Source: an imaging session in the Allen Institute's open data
# VIP cells in a mouse that ran and ignored its task: pictures set their level, and they stay on when the pictures end

This mouse was supposed to lick for water whenever a flashing picture changed. She did so for 1 of 328 changes and spent 80% of the hour running. The session therefore shows what VIP interneurons in her primary visual cortex did while she was active but not performing the task.

VIP cells are best known for following running and arousal, so little visual structure might be expected. Instead, the picture on the screen set the population's level, with a fourfold range between pictures. The highest level built up over several seconds of repetition. When the pictures finally stopped, the cells stayed nearly three times as active as they had been in front of a grey screen an hour earlier.

## The circuit and the experiment

VIP cells are inhibitory neurons named for the vasoactive intestinal peptide they make. Other work has established that they inhibit somatostatin (SST) interneurons, which inhibit pyramidal cells and also inhibit the VIP cells in return. VIP activity can thus release pyramidal cells from inhibition. The mutual inhibition makes a see-saw that vision tips either way: in visual cortex, low-contrast gratings can drive VIP cells, while high contrast suppresses them and favours SST cells (Millman et al., eLife 2020).

Experience also matters. In this task, novel pictures drive VIP cells at each flash. Familiar pictures suppress them, and the cells instead ramp up between flashes (Garrett et al., eLife 2020). This session falls between those stages, since the mouse had seen these eight natural pictures in only one earlier session.

Thirty-four VIP cells were imaged 175 µm deep, in layer 2/3 of a female mouse aged five and a half months. Eleven bright cell bodies supplied about 60% of the population signal; the rest were dim, and a few may be dendrites. A picture flashed for 250 ms every 750 ms, typically about twelve times before another replaced it, and 186 flashes were omitted at random. Five minutes of grey screen came before and after this hour, and a short repeated film ended the session.

Activity is given as the rise in calcium fluorescence above a cell's quiet level (% ΔF/F), and differences as percentage points. "Inferred firing" is an estimate from the sharp rises in that signal. A faint leak of screen light, subtracted from the signals, confirmed the flash times to within one imaging frame. The pictures are numbered here from strongest to weakest.

## The picture sets the population's level

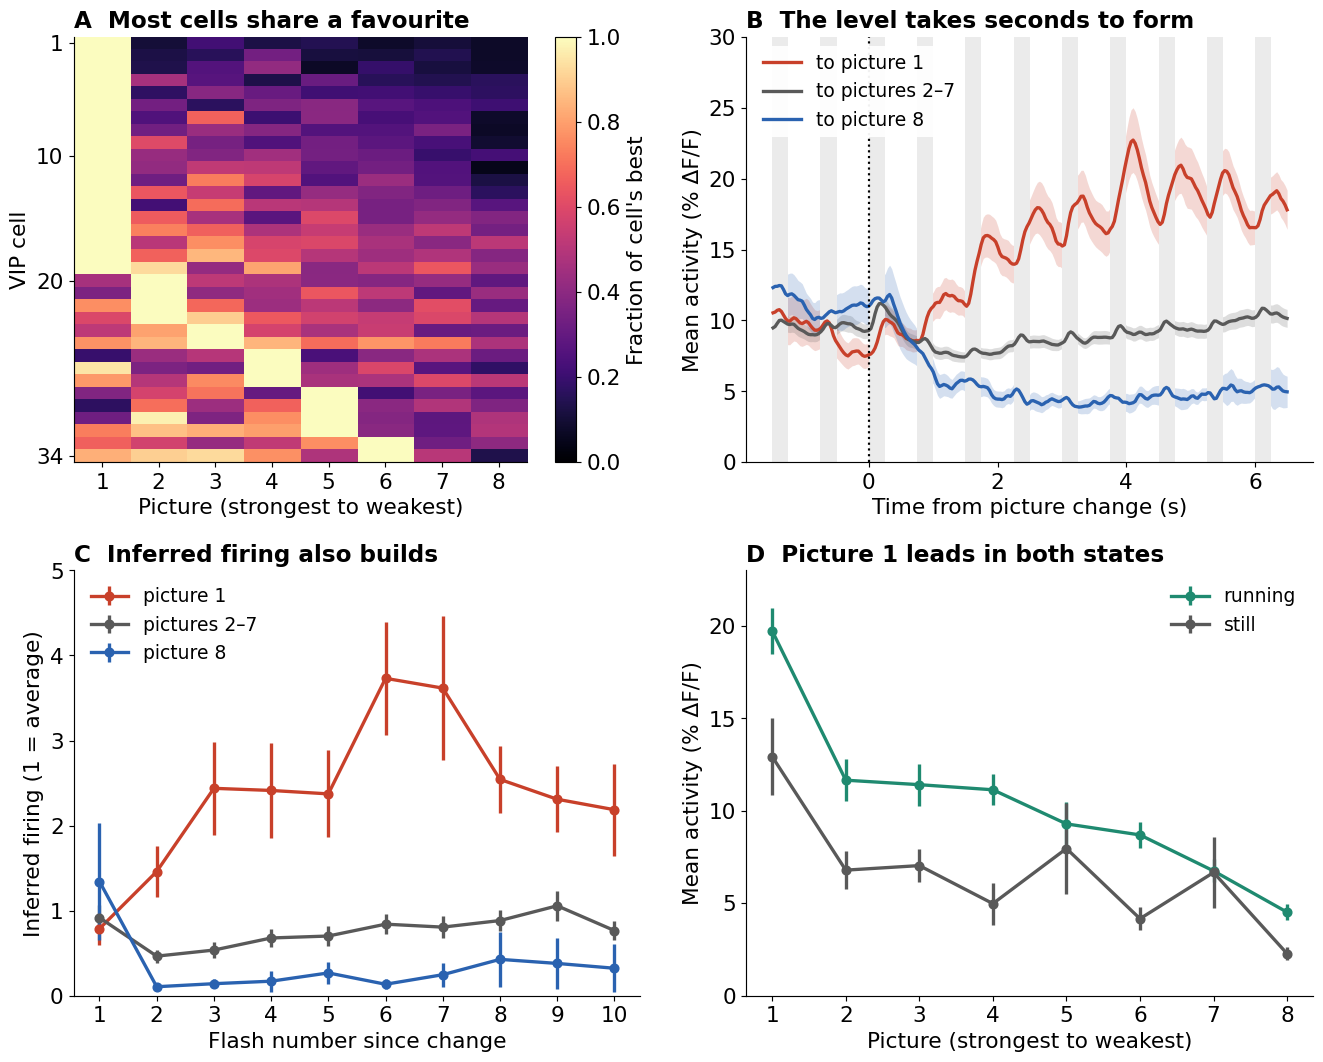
From the fifth flash onward, picture 1 kept the population at 18.0% (95% confidence interval 16.1–20.1) and picture 8 at 4.3% (3.5–5.1). The other six gave 6.4–10.7%. All 34 cells distinguished the pictures better than chance, and 25 did so in inferred firing. The cells largely agreed: 19 were most active with picture 1, and 17 were least active with picture 8 (panel A). Twenty-five kept the same favourite in both halves of the hour.

The population also carried more than a single level. From the fifth flash onward, its pattern during one flash and the following gap identified the picture in 72% of held-out cases, against 12% by chance. Neighbouring cells had slightly more similar preferences than distant ones (correlation of −0.20 between distance and similarity).

Behaviour does not account for this. Mean speed was 19–22 cm/s for every picture, and picture 1 led whether the mouse ran or stood (panel D). The pupil, which follows brightness as well as arousal, differed by only about 3% between pictures and was widest with picture 8. Stray light from surrounding VIP fibres may inflate the agreement among cells, but removing it in full still left levels of 16.3% and 4.3%, with 15 cells favouring picture 1.

A likely explanation is that these cells all view about the same part of the screen and pool input from many nearby neurons. Each picture would then place the local VIP–SST see-saw at a different point, perhaps according to its contrast in that region. This is a guess, because the pictures themselves were not available for measurement.

## Repetition builds the response, and a change briefly lowers it

Many cortical neurons respond most to the first flash of a new picture and then adapt. The VIP population did the reverse with picture 1. It stood at 9.1% during the first flash and 18.4% during flashes five to eight, peaking about four seconds after the change (panel B).

Calcium signals are slow, fading here over about a second, so a constant response would pile up by itself. That is not the whole explanation. With the fading allowed for, activity still rose from 10% to 19%, most of the way by the third flash. Inferred firing rose nearly fourfold (panel C), with a significant increase in 13 cells. The first flash was not ignored, however. It produced a step of 2.4 points, against 2.5–6.6 for the next eight flashes, so some of the growth lies in activity sustained between flashes.

Across all pictures, a change produced a small, brief rise of 1.2 points, detectable in 23 cells, and then a dip. During the second flash, inferred firing was only 55% of its eventual level, and it recovered by about the sixth.

One tempting reading fails. During the first flash of a new picture, the population pattern matched the previous picture more often than the present one (49% against 17%), which looks like a memory. With calcium fading allowed for, the match to the previous picture fell to 16%, near chance, and the present picture led with 23%. Lingering calcium is enough to explain most of that apparent memory.

VIP cells are known to grow more responsive over seconds of steady stimulation while most SST cells weaken (Heintz et al., Nature Communications 2022). The same process could operate across separate flashes. A new picture would recruit fresh SST inhibition, and each repeat would wear some of it away.

## The picture decides when in the cycle a cell is active

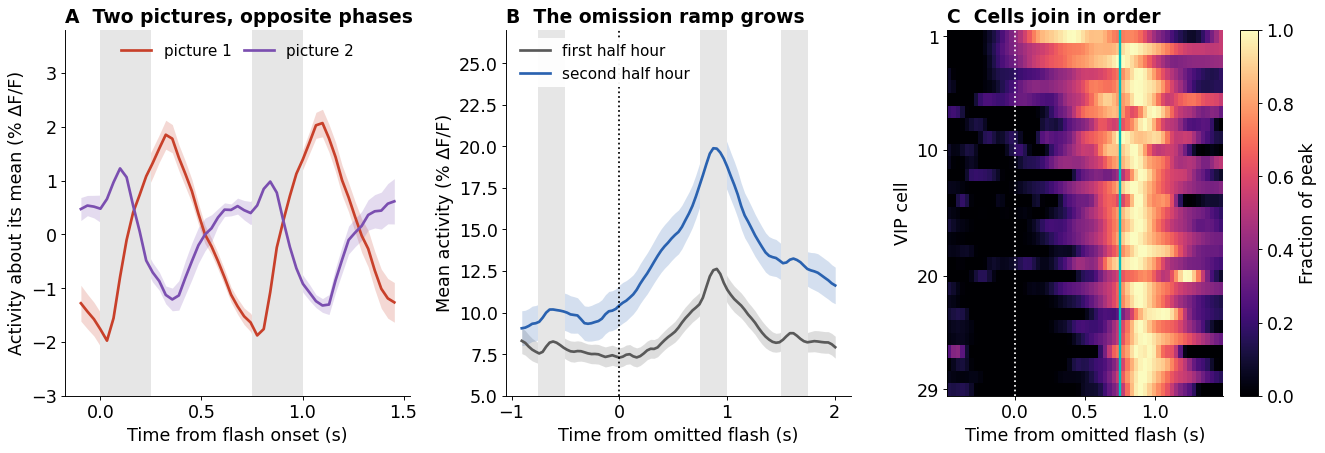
Pictures 1 and 2 moved the population in nearly opposite phase (panel A, where grey bars mark flashes). With picture 1, activity climbed through the flash and peaked about a third of a second after its onset. Twenty-one cells rose significantly across the flash and only one fell. With picture 2, activity climbed in the grey gap, crested about 0.1 s into the next flash and was then pushed down. Fifteen cells fell across that flash and only one rose.

Cells had their own leanings: over all pictures, 19 rose with the flash and 5 rose in the gap. Yet 13 cells rose significantly with at least one picture and fell with another.

These resemble the two patterns that earlier work tied to novel and to familiar pictures. Here they occurred in the same cells on the same day, with pictures of equally brief acquaintance. Familiarity alone therefore cannot set a VIP cell's timing. More probably each flash delivers both excitation and inhibition, and the content of the picture decides which wins. Learning may shift that balance for all pictures, leaving them on both sides of the tipping point at this intermediate stage.

## A missing flash releases the cells in a repeatable order

When a flash was omitted, 29 of 34 cells ramped up, or 23 with surrounding fluorescence fully removed. The population rose from 8.6% to about 14% by the time the pictures resumed, peaked at 16.0% some 0.15 s into the returning flash, and then fell quickly. Such ramps are standard for VIP cells. Here they appeared on only the second day with these pictures, in an animal earning almost nothing from them.

The cells joined the ramp at different times (panel C, where the blue line marks the next flash). Three reached half height within about 0.1 s of the moment the flash was due. The median cell took 0.54 s and the last 0.70 s. This order repeated in separate halves of the omissions (rank correlation 0.60). It also followed each cell's everyday behaviour: cells that rose in ordinary gaps came first, and flash-driven cells came last (rank correlation 0.64).

The ramp was an unreliable report of any single omission. Only 21% of omissions produced a rise beyond the range that covered 95% of ordinary flashes. Its mean size depended on the interrupted picture, from no further rise after picture 2 to 11 points after picture 6. It did not need running, averaging 7.9 points in 30 omissions at rest and 3.8 in 142 while running.

The ramp also grew, from 2.9 points in the first half hour to 6.5 in the second (panel B), with 25 of the 29 cells increasing. The growth survived allowance for picture and running, although it was uneven and the third quarter of the hour had the largest ramps.

These features fit recovery from the last picture better than a dedicated alarm for a broken expectation. Electrical recordings in this task led to a similar conclusion, since firing in visual cortex ramped straight through the time of the missing flash (Nitzan and Buzsáki, Science Advances 2025). This session cannot exclude a contribution from expectation, because the rhythm never varied.

## After the pictures end, the cells stay on for five minutes

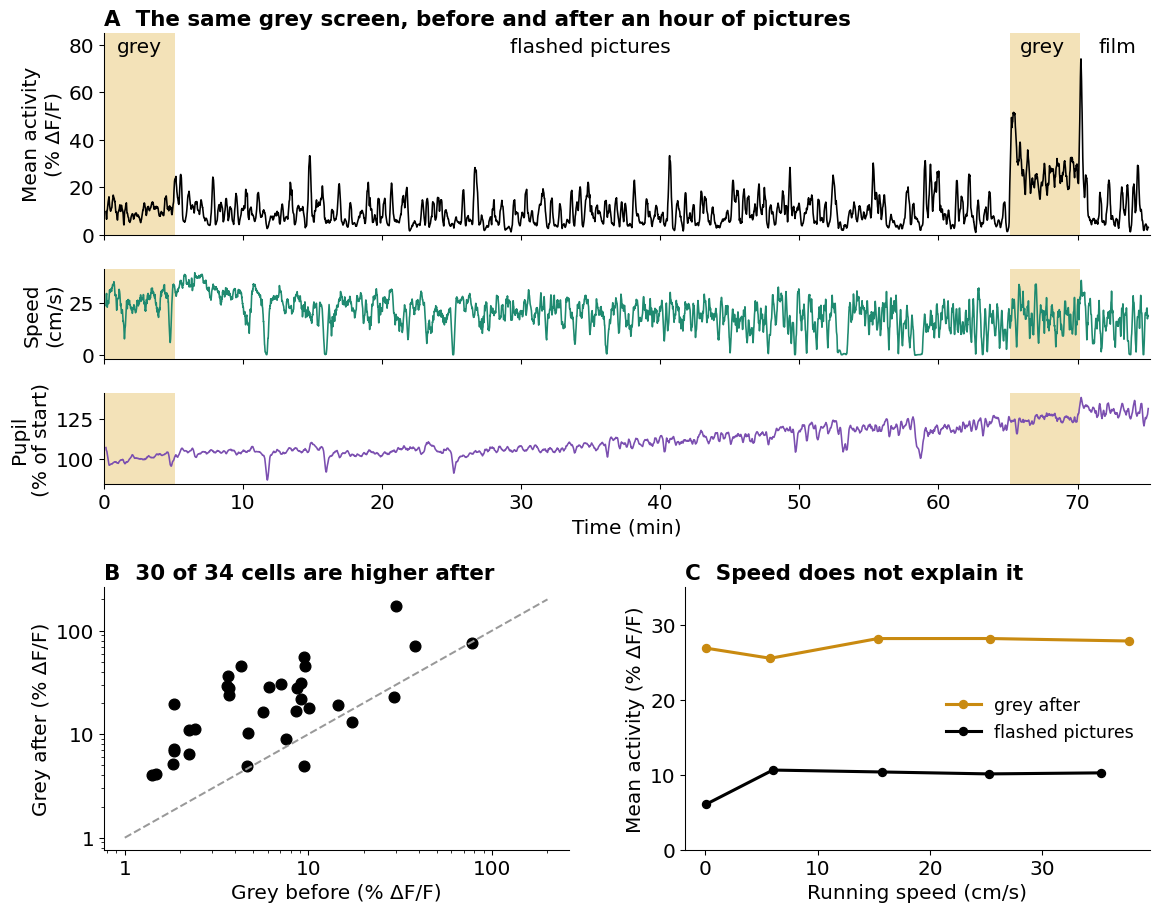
The largest sustained signal of the session came when there was nothing to see (panel A, where smoothing flattens brief peaks). Two seconds after the last flash, the population reached 78%. It averaged 47% over the first half minute and was still at 26% in the last two minutes of grey. The mean for the five minutes was 27.5%, whereas no five-minute stretch of pictures exceeded about 13%.

A blank screen is not enough to do this. The opening grey period gave 10.3%, about the same as the first five minutes of pictures. Thirty of 34 cells were more active in the closing grey than in the opening one (panel B), and inferred firing was 2.9 times as high.

Slow drift of the microscope cannot explain so abrupt a step. All 34 cells rose above their level in the last five minutes of pictures, when the population stood at 8.4%. The mouse ran more slowly than in the opening grey, at 19 against 26 cm/s. Her pupil had widened by 25% over the session, but by only 3% between the last five minutes of pictures and the grey that followed. Running, moreover, no longer raised the population as it had during the pictures: the level was 28% when she ran and 27% when she stood (panel C).

Cells with larger omission ramps tended to gain more between the two grey periods (rank correlation 0.49), although much of this reflects their larger signals overall. One guess is that an hour of stimulation slowly raises VIP excitability, or weakens the inhibition onto these cells, while each flash keeps the change hidden. An omission would expose it for a moment and the end of the pictures would expose it fully. That would also explain why the ramps grew. A slow change in arousal, which the widening pupil suggests, could equally supply the hidden drive. The transition happened only once, so the two cannot be separated, and a few minutes of pictures might have done as much as an hour.

Visual input did not switch the state off at once. The start of the film drove the highest peak of the session, 111%, along with a sprint and a pupil dilation. After the first 30-second showing, the population settled to 9.6%. The very first picture flash of the session had also produced a burst, to 57%, although about a dozen later bursts during the pictures were as large.

## During the pictures, running acts as a switch

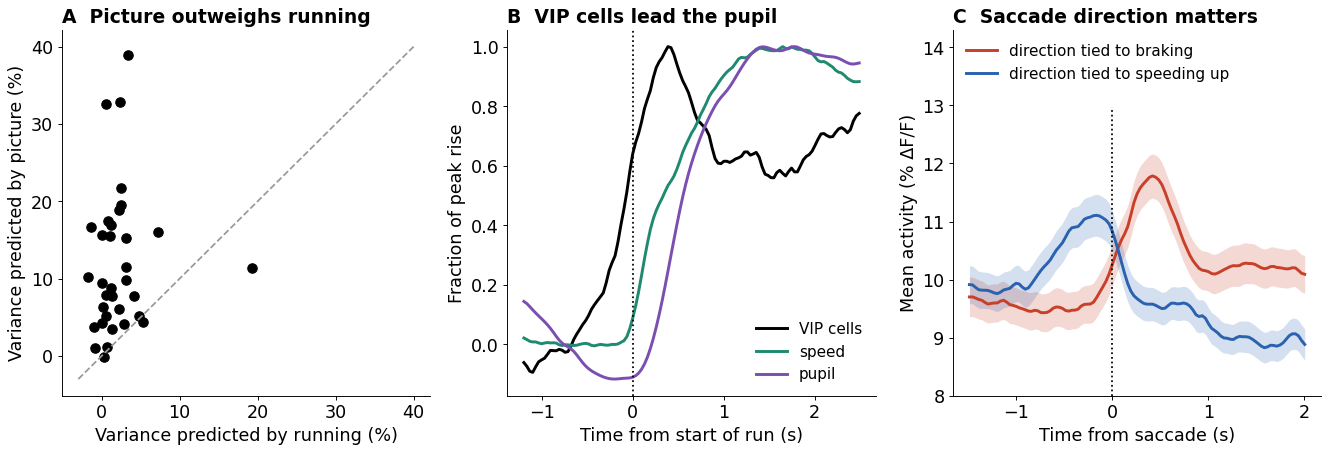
During the pictures, 31 of 34 cells were significantly more active when the mouse ran, or 27 with surrounding fluorescence fully removed, as expected of VIP cells. Speed itself hardly mattered. The population stood at 6.0% at rest and at 10.0–10.5% in every speed range up to more than 40 cm/s, although the mouse only passed briefly through the slowest speeds.

Running therefore predicted little of the flash-to-flash variation. In held-out data it accounted for 1.2% of the median cell's variance and the pupil for 1.5%, against 9.6% for the recent sequence of pictures. Pictures beat running in 31 cells (panel A). This ranking belongs to a mouse that rarely rested for long, and it might reverse in one that alternated between drowsiness and activity. Even with all measured factors combined, about four fifths of the median cell's variance went unexplained.

The cells rose with the first stirrings of a run. Over 125 starts, they reached half their rise about 0.06 s before the wheel was clearly turning. The brain began to jostle at about the same time, so the mouse was probably already moving. Speed reached half its rise 0.36 s after the wheel started and the pupil 0.58 s after it (panel B). VIP cells therefore led the pupil by about 0.6 s. An early signal that levels off fits a shared command for changing state, such as the cholinergic input thought to recruit VIP cells during locomotion, better than feedback about speed.

The three cells that running did not raise had another preference. They were two to five times as active during a handful of stationary bouts of unrewarded licking as during running. The eye was often obscured at those times, so the mouse may have been grooming. They could be a distinct VIP subtype, but the bouts were few and also shifted the brain slightly.

## The cells rise after eye movements in one direction and before those in the other

The mouse made about 24 rapid horizontal eye movements, or saccades, per minute during the pictures. Those in one direction accompanied braking, by 6 cm/s on average, and those in the other accompanied a gain of 12 cm/s. VIP activity rose by 2.0 points across the braking saccades, with 31 of 34 cells increasing (panel C). Braking without a saccade brought no such rise.

Saccades in the other direction came at the end of a rise. Activity climbed by about 1.2 points beforehand, again in 31 cells, and fell by 1.3 points across the saccade. That fall was mainly a return to the earlier level, followed a second later by a shallow dip of 0.8 points.

A similar asymmetry appeared in the opening grey period, with a rise of 4.7 points across braking saccades and a fall of 1.8 across the others, so it does not require a picture to sweep across the retina. Mouse visual cortex is known to receive a non-visual, direction-specific saccade signal from the pulvinar nucleus of the thalamus (Miura and Scanziani, Nature 2022), which is a plausible source of the rise with braking saccades. The rise before the others starts over half a second ahead of the eye, and may belong to the surge in running.

This is the least secure finding. The brain also shifted slightly, in opposite directions for the two kinds of saccade. Allowing for sideways brain motion and speed left the fluorescence effect intact but cut the effect on inferred firing by about a third. Motion in depth was not measured, and the signal could belong to the accompanying change of posture.

## What this adds up to

In this one patch of cortex in one mouse, VIP activity was shaped on several time scales. Movement and the phase of the flash acted within a second, the repeated picture set a level over several seconds, and something that changed between the start and end of the hour set the response to a blank screen. Almost none of it was accompanied by task performance or reward.

If these cells inhibit SST cells as they do elsewhere, then the release of pyramidal cells from inhibition depends on what is on the screen and on how long it has been there, as well as on whether the animal is moving. Neither SST nor pyramidal cells were recorded, so that consequence remains a prediction.

